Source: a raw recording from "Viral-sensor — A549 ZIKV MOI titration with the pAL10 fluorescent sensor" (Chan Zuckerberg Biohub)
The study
Live A549 human lung adenocarcinoma cells carrying a fluorescent Zika-virus sensor were imaged over time on a Dragonfly confocal, in an uninfected control well and in wells given Zika virus at MOI 0.2, 1 or 5 (16 fields per condition).

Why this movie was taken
It is one field of the MOI 0.2 well, the lowest dose, in a collection made to compare sensor readout across virus doses; it was not chosen for what it shows. Left panel: pAL10 fluorescence (GFP readout, white). Right panel: label-free phase of the same field, one plane. From general knowledge, not the record, sensors of this kind are anchored in the endoplasmic reticulum and enter the nucleus once cut by the viral protease. 100 frames, 30 min apart, 0 to 49.5 h after the first frame; time since infection is not recorded. 0.412 µm per pixel. Fluorescence is a projection that may not span the full cell depth, reduced in size, with fixed contrast and gamma 0.7; bright parts can saturate. Bleaching, drift and focus are uncorrected. Fields of one well may overlap.

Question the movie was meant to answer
At this dose, does the sensor's brightness or location within cells change over time, in which cells and when, and do the cells' shape or number change?

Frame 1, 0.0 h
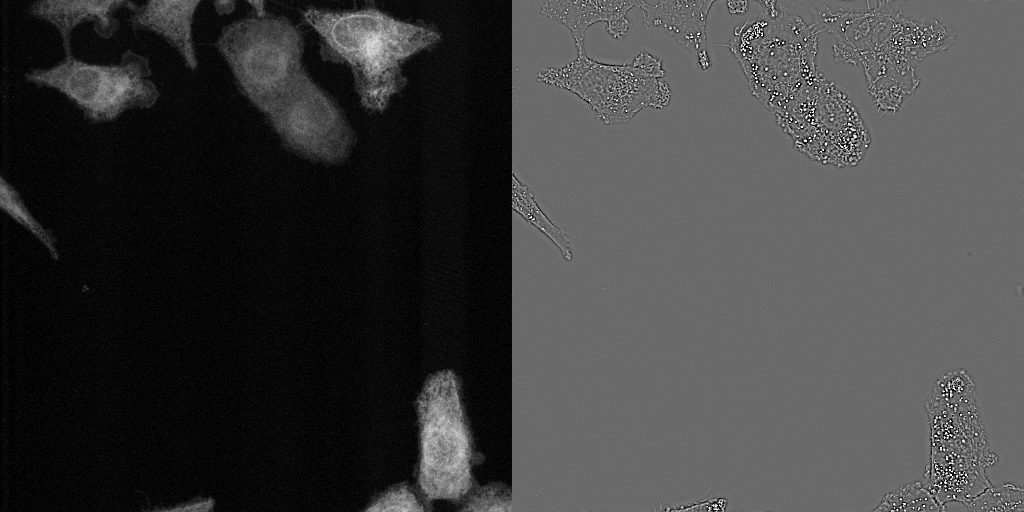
These A549 cells, an alveolar type II-like lung carcinoma line, carry pAL10, a GFP sensor that reports Zika protease activity. Zika copies its RNA on remodelled ER membranes, where its polyprotein is cut by host enzymes and by the viral protease NS2B-NS3. Sensors of this kind are generally tethered to the ER, and once cut, their GFP moves into the nucleus. Nuclear gain with cytoplasmic loss would therefore mark a cell in which viral protein is being made and is active. At MOI 0.2, only about 18% of cells should receive virus from the inoculum if it distributes randomly, so later conversions could come from spread.

For now the sensor looks mostly uncut. In the left-hand polygonal cell and the brightest upper cell, pAL10 follows a reticular cytoplasm and outlines the nuclear envelope, which is continuous with the ER, around a darker nucleus. The large touching pair and the tall lower cell have less nuclear contrast, probably because cytoplasm above and below adds to the projection, though early cleavage cannot be excluded. Expression varies between cells. The sparse cells are spread and attached, some with lamellae; abundant phase-dense granules in the pair and the tall cell are probably lipid droplets or lamellar-type vesicles, and are not by themselves signs of infection.

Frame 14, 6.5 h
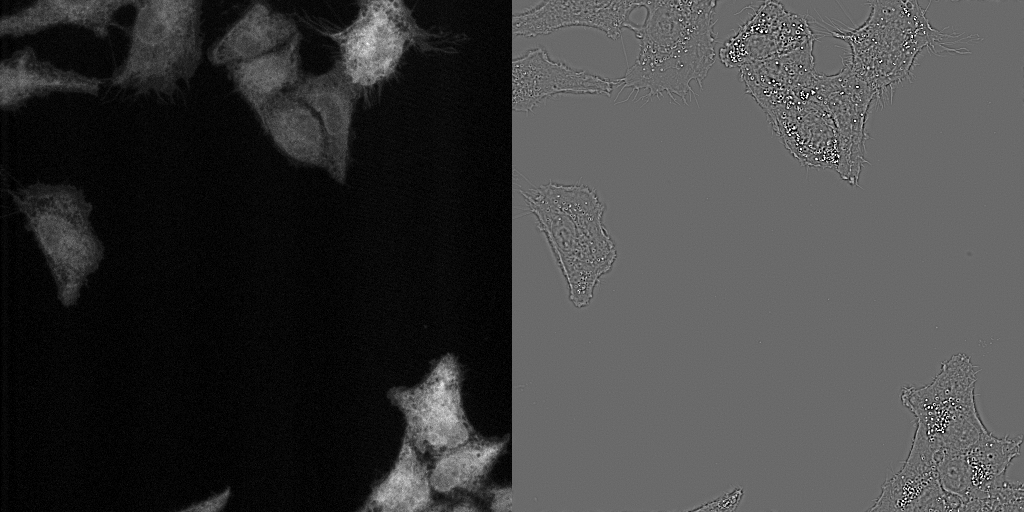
The cells are mainly proliferating and migrating, with no clear sign yet that the protease has released the sensor. The tall lower cell rounded by 0.5 h and had split into two compact daughters with retraction fibres by 1.0 h, which reattached and flattened over the next few hours. Its recorded pAL10 fell to about a third as it rounded, probably because a mitotic cell rises above the imaged depth, and recovered by 1.5 h; the still-compact daughters are then slightly brighter than their mother, which fits the same sensor packed into thicker bodies rather than new synthesis. In the large pair, the upper member rounded at 4.5 h and had split by 5.0 h, when the lower member rounded in turn; four smaller cells occupied the pair's place by 5.5 h, so both divided. Their large size at the start was therefore probably partly late cell-cycle growth.

The left-edge cell crawled into the open space, broadening its lamella, with a darker nucleus inside a pAL10-rich rim at 4.5 h. By 6.5 h that nucleus and some daughters' nuclei contrast less with the cytoplasm, but none stands out as clearly brighter. Changing cell thickness could explain this; early cleavage cannot be excluded.

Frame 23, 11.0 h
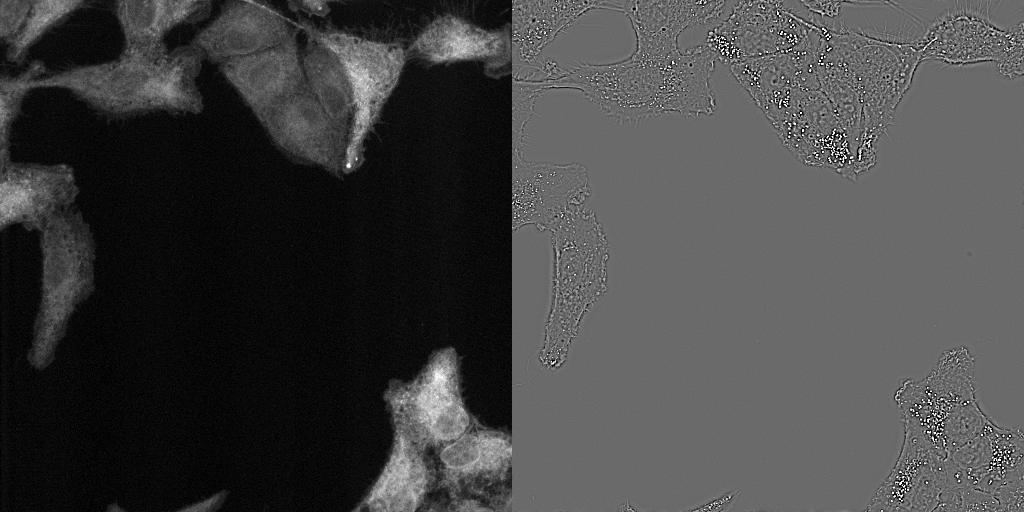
The cells are still migrating and settling after division, and the sensor still looks mostly uncut. The left-edge cell's nucleus, which had lost contrast at 6.5 h, is darker than its cytoplasm at 8.0 h, blends in around 9.0–9.5 h, and is dark again by 10.0–11.0 h. Nuclei in the lower group lose and regain their pAL10-rich rims at similar times. A shared, reversible change fits focus or cell thickness better than cleavage, which should build up GFP in individual nuclei. This weakens the earlier suspicion of cleavage without ruling out a small cut fraction.

The left-edge cell elongates, and a brighter cell crawls in beside it from about 9 h. The upper-left cell advances into open space, drawing out a thin tail by 11.0 h. The pair's probable daughters flatten into a cohesive island, while a brighter neighbour extends along its flank. Its bright tip spot could be sensor packed into a thick process or vesicles. I see no clear division or death; newcomers at the edges change the local count by migration.

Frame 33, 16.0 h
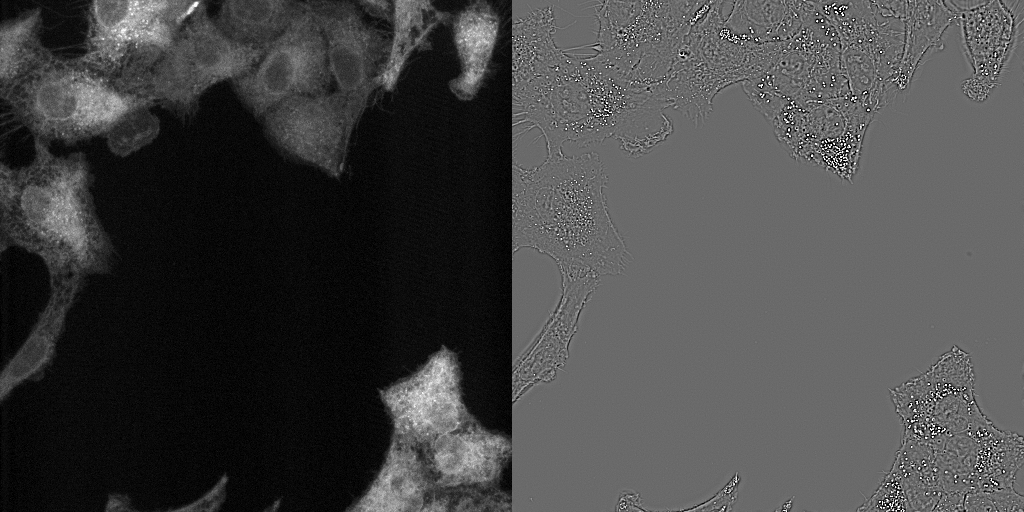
The cells are still migrating, and pAL10 stays mostly ER-like, with no convincing nuclear build-up. Two brighter cells crawl in from the left, and as their nuclei enter view (about 13.5–15.0 h) each is darker than the granular, sensor-rich cytoplasm beside it and outlined by a rim, as expected for uncut sensor. The upper one pushes out a broad, ruffled lamella between 15.0 and 16.0 h; its dimness fits a thin protrusion that ER has barely entered. The dimmer elongated cell below moves away, trailing a reticular process.

The upper-left cell thins and loses its tail after 13.5 h and joins the island. The bright neighbour withdraws from the island's flank by 12.0 h, taking its tip spot with it, so that spot belonged to a transient process.

The island's lowest cell is worth watching: its nuclear region is as bright as its cytoplasm while neighbouring nuclei are dark. Thickness probably explains this, but a small cut fraction is possible. I see no clear division or death.

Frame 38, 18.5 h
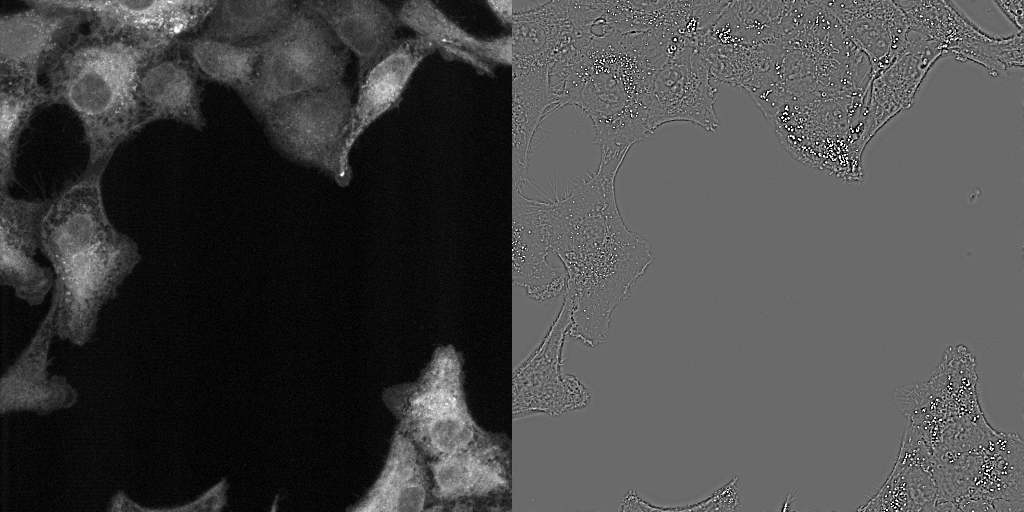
The cells are dividing again, while pAL10 stays ER-like. The thin cell at the island's right flank rounds at 16.5 h and leaves two small daughters by 17.0 h; one elongates down the flank, ending in a bright tip by 18.5 h, the other extends away. The dim upper-left cell follows, leaving retraction fibres at 16.5 h, rounding by 17.0 h and giving two daughters by 17.5 h. These flatten within the next hour, and the better-resolved one shows a faint nuclear rim, as expected if uncut sensor returned with the re-formed envelope. A third cell rounds at the upper-right edge, trailing long retraction fibres at 16.5–17.0 h; by 17.5 h two small round bodies lie there, so it probably divides too, and the area is spread again by 18.5 h.

The upper crawling cell retracts its ruffled lamella by 16.5 h, and its nucleus is clearly dark and rimmed by 18.5 h. The cell below advances with a new lamella, its nucleus still dimmer than the dense perinuclear ER. The island's lowest cell has not gained nuclear signal, which weakens that suspicion. I see no death.

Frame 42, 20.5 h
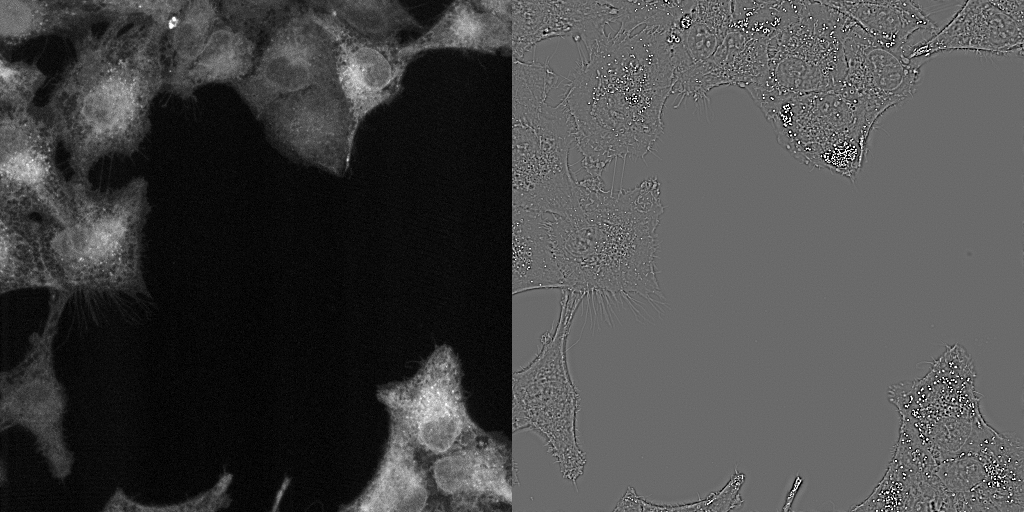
The cells are spreading and steering into the open space, and pAL10 remains mostly ER-like. The two crawling cells at the left lose their broad connection by 19.0 h, leaving thin fibres strung between them that persist, fewer and shorter, to 20.5 h. The lower cell keeps changing direction: it pushes a lamella down and outward at 19.5 h, has two competing lobes at 20.0 h, and by 20.5 h keeps the upper one while its lower edge withdraws, leaving retraction fibres. Its dense perinuclear ER swings with the active edge; with lobes turning over every half hour, the cell is probably testing directions rather than settling on a front.

The upper cell's nucleus, dark and rimmed at 18.5 h, blends in by 20.0 h and is faintly outlined again at 20.5 h. Changing thickness as the cell moves is the likelier cause, since no lasting nuclear gain appears. The flank daughter broadens and now shows a clearly rimmed, darker nucleus, strengthening the case for uncut sensor there. I see no division or death.

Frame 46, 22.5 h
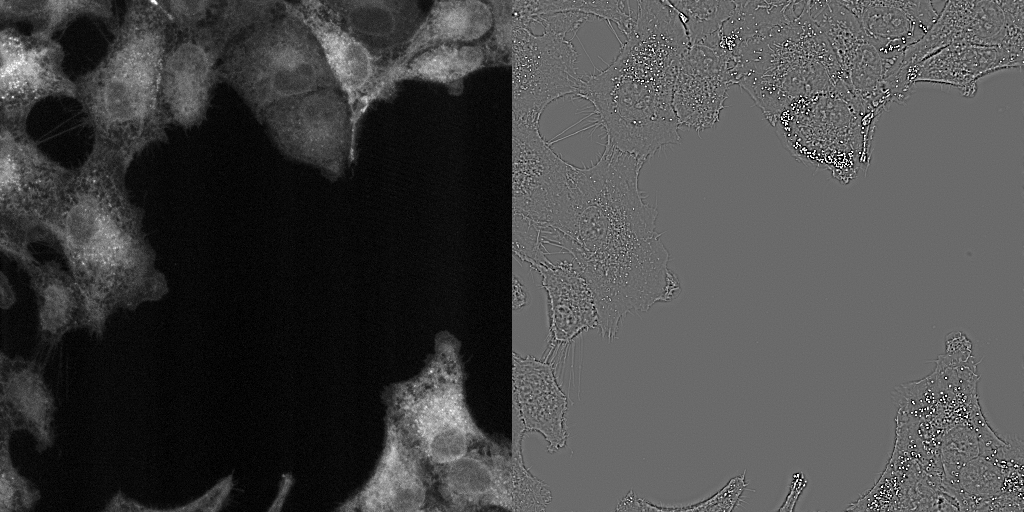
The cells are still dividing and rearranging, with no convincing pAL10 release into nuclei. The dim, elongated cell below the crawling pair rounds by 21.0 h while keeping a long process, and has two daughters by 21.5 h. One stretches along the line of that process and settles against the crawling cell; the other flattens below, with thin fibres between them at 22.5 h. The upper daughter's centre is brighter than its margins, which its compact thickness could explain, but its nucleus merits following.

The upper crawling cell extends lamellae outward and downward, and by 22.0 h a broad reticular bridge again joins the pair, although a gap crossed by fibres opens behind it. The lower cell's upper lobe does not last: it pushes downward by 21.5 h and outward again by 22.5 h, still without a stable front. Both nuclei are dimmer than the adjacent ER at 22.5 h, supporting uncut sensor. A cell entering from the right adds to the count; I see no death.

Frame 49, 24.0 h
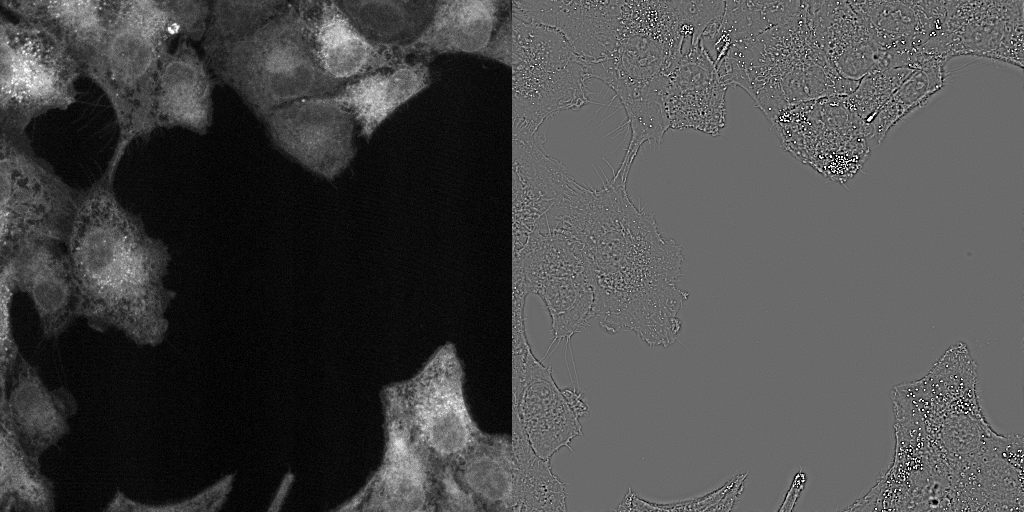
The lower crawling cell is pulling away from its upper neighbour while still attached. Their broad reticular bridge narrows steadily from 23.0 h and by 24.0 h is a taut stalk, with fine fibres projecting into the enlarged gap. The cell keeps a ruffled front on its free side, so traction there is probably stretching an adhesion that has not yet let go. Its nucleus stays dimmer than the dense, punctate perinuclear ER, as expected for uncut pAL10.

The upper daughter from the 21.5 h division has flattened, and its nucleus is now dark inside a sensor-rich rim. Its bright centre at 22.5 h was therefore probably compact thickness, not cleavage. Its sister sends out a small ruffled lamella by 24.0 h.

At the island's right flank, the bright-tipped process disappears by 23.5–24.0 h as the flank daughter becomes compact, still with a rimmed nucleus. The cell to its right crawls in and settles against the island. I see no division, death or convincing nuclear gain.

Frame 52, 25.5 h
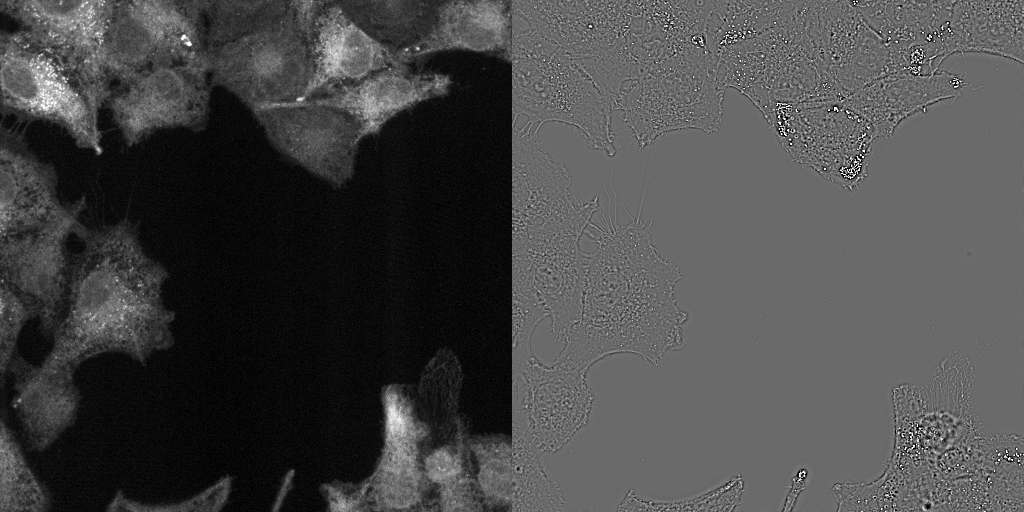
The lower crawling cell is all but free of its upper neighbour. Their taut stalk thins to a single thread by 25.0 h and by 25.5 h to a faint fibre hard to follow across the whole gap, while the cell's lower edge reaches the dim cell below. The bright upper-left cell draws out a tapered process into the space. Its nucleus is plainly dark beside punctate, pAL10-rich cytoplasm, as expected for uncut sensor. At the island's flank, the cell that came in from the right elongates in both directions, with a brief lamella at its outer tip at 25.0 h, while the compact flank daughter above it stays put.

The clearest new event is in the lower-right group, where a bright granular cell most likely rounds to divide. It is still spread at 24.5 h, with a dimmer, rimmed nucleus. By 25.0 h it has pulled in to a mottled body with a small dark centre, perhaps chromosomes excluding sensor, and by 25.5 h it leaves a faint fibrous footprint beside a lumpy, raised mass in phase that gives little matching fluorescence, as expected if it rises above the imaged depth. Death with sensor loss is the alternative. A small bright round body nearby could be part of it. No nuclear gain came first, so I would not attribute this to Zika.

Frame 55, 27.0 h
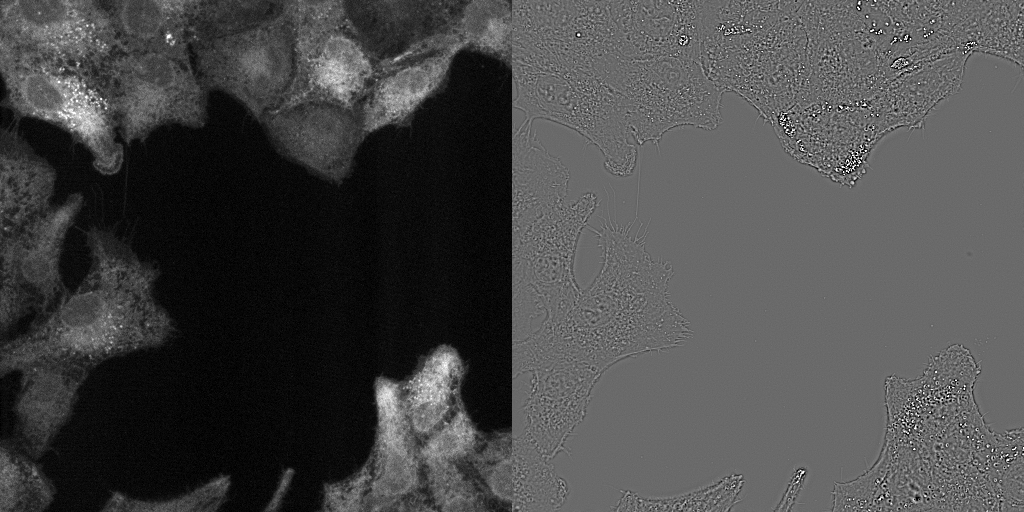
The lower-right cell that rounded up has most likely divided. By 26.0 h a bright, granular cell has refilled the fibrous footprint, and a smaller compact cell lies just below, where the small round body was. These are probably sister cells, with one still above the imaged depth at 25.5 h. The upper cell respread within about half an hour, probably along adhesions and retraction fibres left by its mother. By 26.5–27.0 h its rimmed nucleus is dimmer than the punctate cytoplasm, so pAL10 probably returned to the ER and re-formed envelope uncut.

At the left, the crawling cell has lost its broad side lobes and points outward, while a trailing process settles against its lower neighbours. One very fine fibre still runs from it across the gap to its former partner at 26.0–27.0 h, a retraction fibre rather than a cell bridge. The upper-left cell's tapered process ends in a small rounded lamella by 27.0 h, and the newcomer at the island's flank has withdrawn its long process. The bright flank daughter above it loses nuclear contrast at 27.0 h, probably through compaction, but deserves following.

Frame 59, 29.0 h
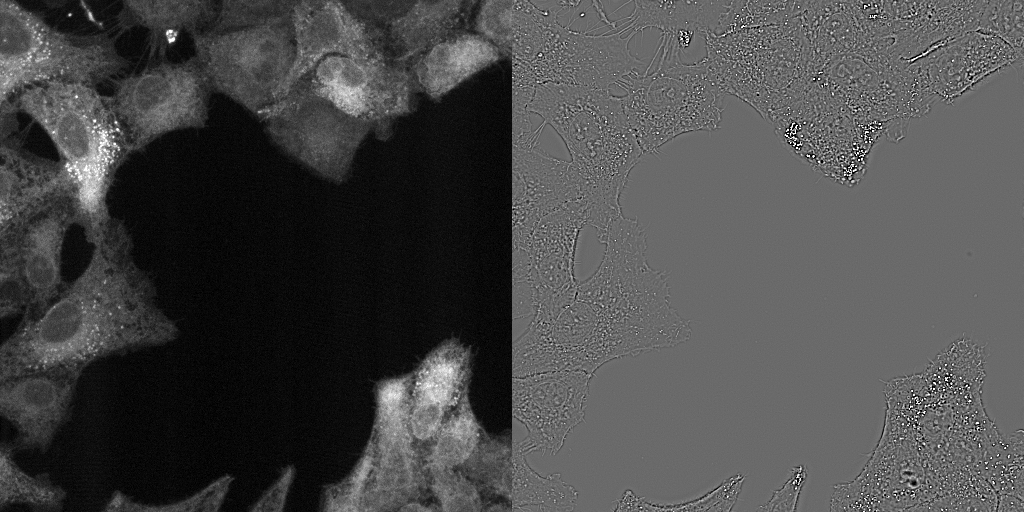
The upper-left granular cell closes the space to the lower crawling cell, which had been open, by migrating into it from above while the lower cell meets it. Its ruffled tip advances at 27.5 h, sends out a second short lobe that is gone by 28.5 h, and reaches the lower cells around 28.0 h. The crawling cell pushes a thin lamella upward, and by 28.5 h the two are joined by a narrow neck that remains at 29.0 h, probably a young adhesive contact. The granular cell's body and nucleus follow, opening gaps crossed by fibres behind it. Its pAL10-rich puncta stay packed between nucleus and front, perhaps ER aggregates or vesicles, while its nucleus remains dark and rimmed, so the sensor looks uncut.

The bright island cell flagged at 27.0 h again shows a dimmer, outlined nucleus by 29.0 h, so compaction explains that loss of contrast better than cleavage. Its bright right-hand neighbour pulls away and becomes compact. I see no division, death or convincing nuclear gain.

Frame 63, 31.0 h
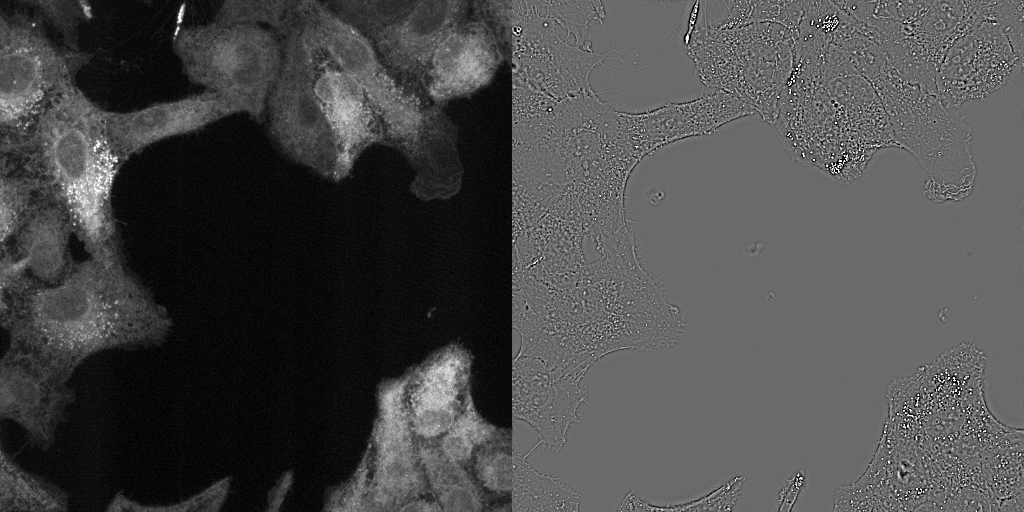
The cells at the left and in the island are being pulled into one continuous margin around the open space, and pAL10 still looks uncut. The cell between the granular cell and the island stays attached to both and is drawn out from a compact polygon at 29.0 h into a narrow bridge by 30.5–31.0 h. Its smooth concave edges suggest tension between anchored ends, probably carried by actomyosin. The gap behind the granular cell closes by about 30.0 h, and its neck to the crawling cell broadens, a contact that has now held for about 3 h.

At the island's right flank, a cell pushes out a pointed process at 30.0 h that becomes a broad, rounded lamella with a ruffled tip by 31.0 h. The lamella is dim, as expected where little ER has followed.

Nuclei of the granular and crawling cells lose contrast at 30.5 h but are darker than the adjacent cytoplasm again by 31.0 h, fitting focus or thickness rather than cleavage. I see no clear division or death.

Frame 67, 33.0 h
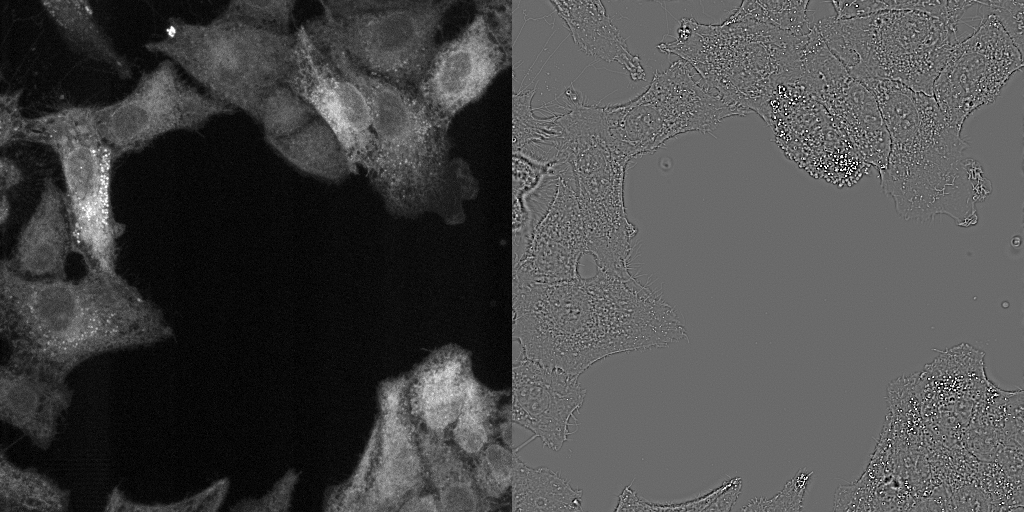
A dim cell at the island's lower edge divides. It is spread with a dark nucleus at 31.0 h, rounds into a refractile ball by 31.5 h, and leaves two daughters by 32.0 h that flatten side by side, still dim, by 33.0 h. The ball itself was dim, which supports the earlier view that a mitotic cell can rise above the imaged depth.

The bridge cell pushes a lamella into the gap behind it at 32.0 h, then becomes star-shaped, keeping only a thin link to the island; tension there is probably being redistributed. The granular cell narrows into a column as the left-edge cell withdraws, leaving fibres. A thick, refractile edge there at 33.0 h suggests rounding, but mitosis and death cannot be separated.

The right-flank cell retracts one lamella and builds another while its punctate ER follows. pAL10 still outlines darker nuclei in the bridge cell and right island. In the lower-right group, smooth nucleus-sized areas match or exceed nearby cytoplasm at 33.0 h; compaction is likeliest, but they deserve following.

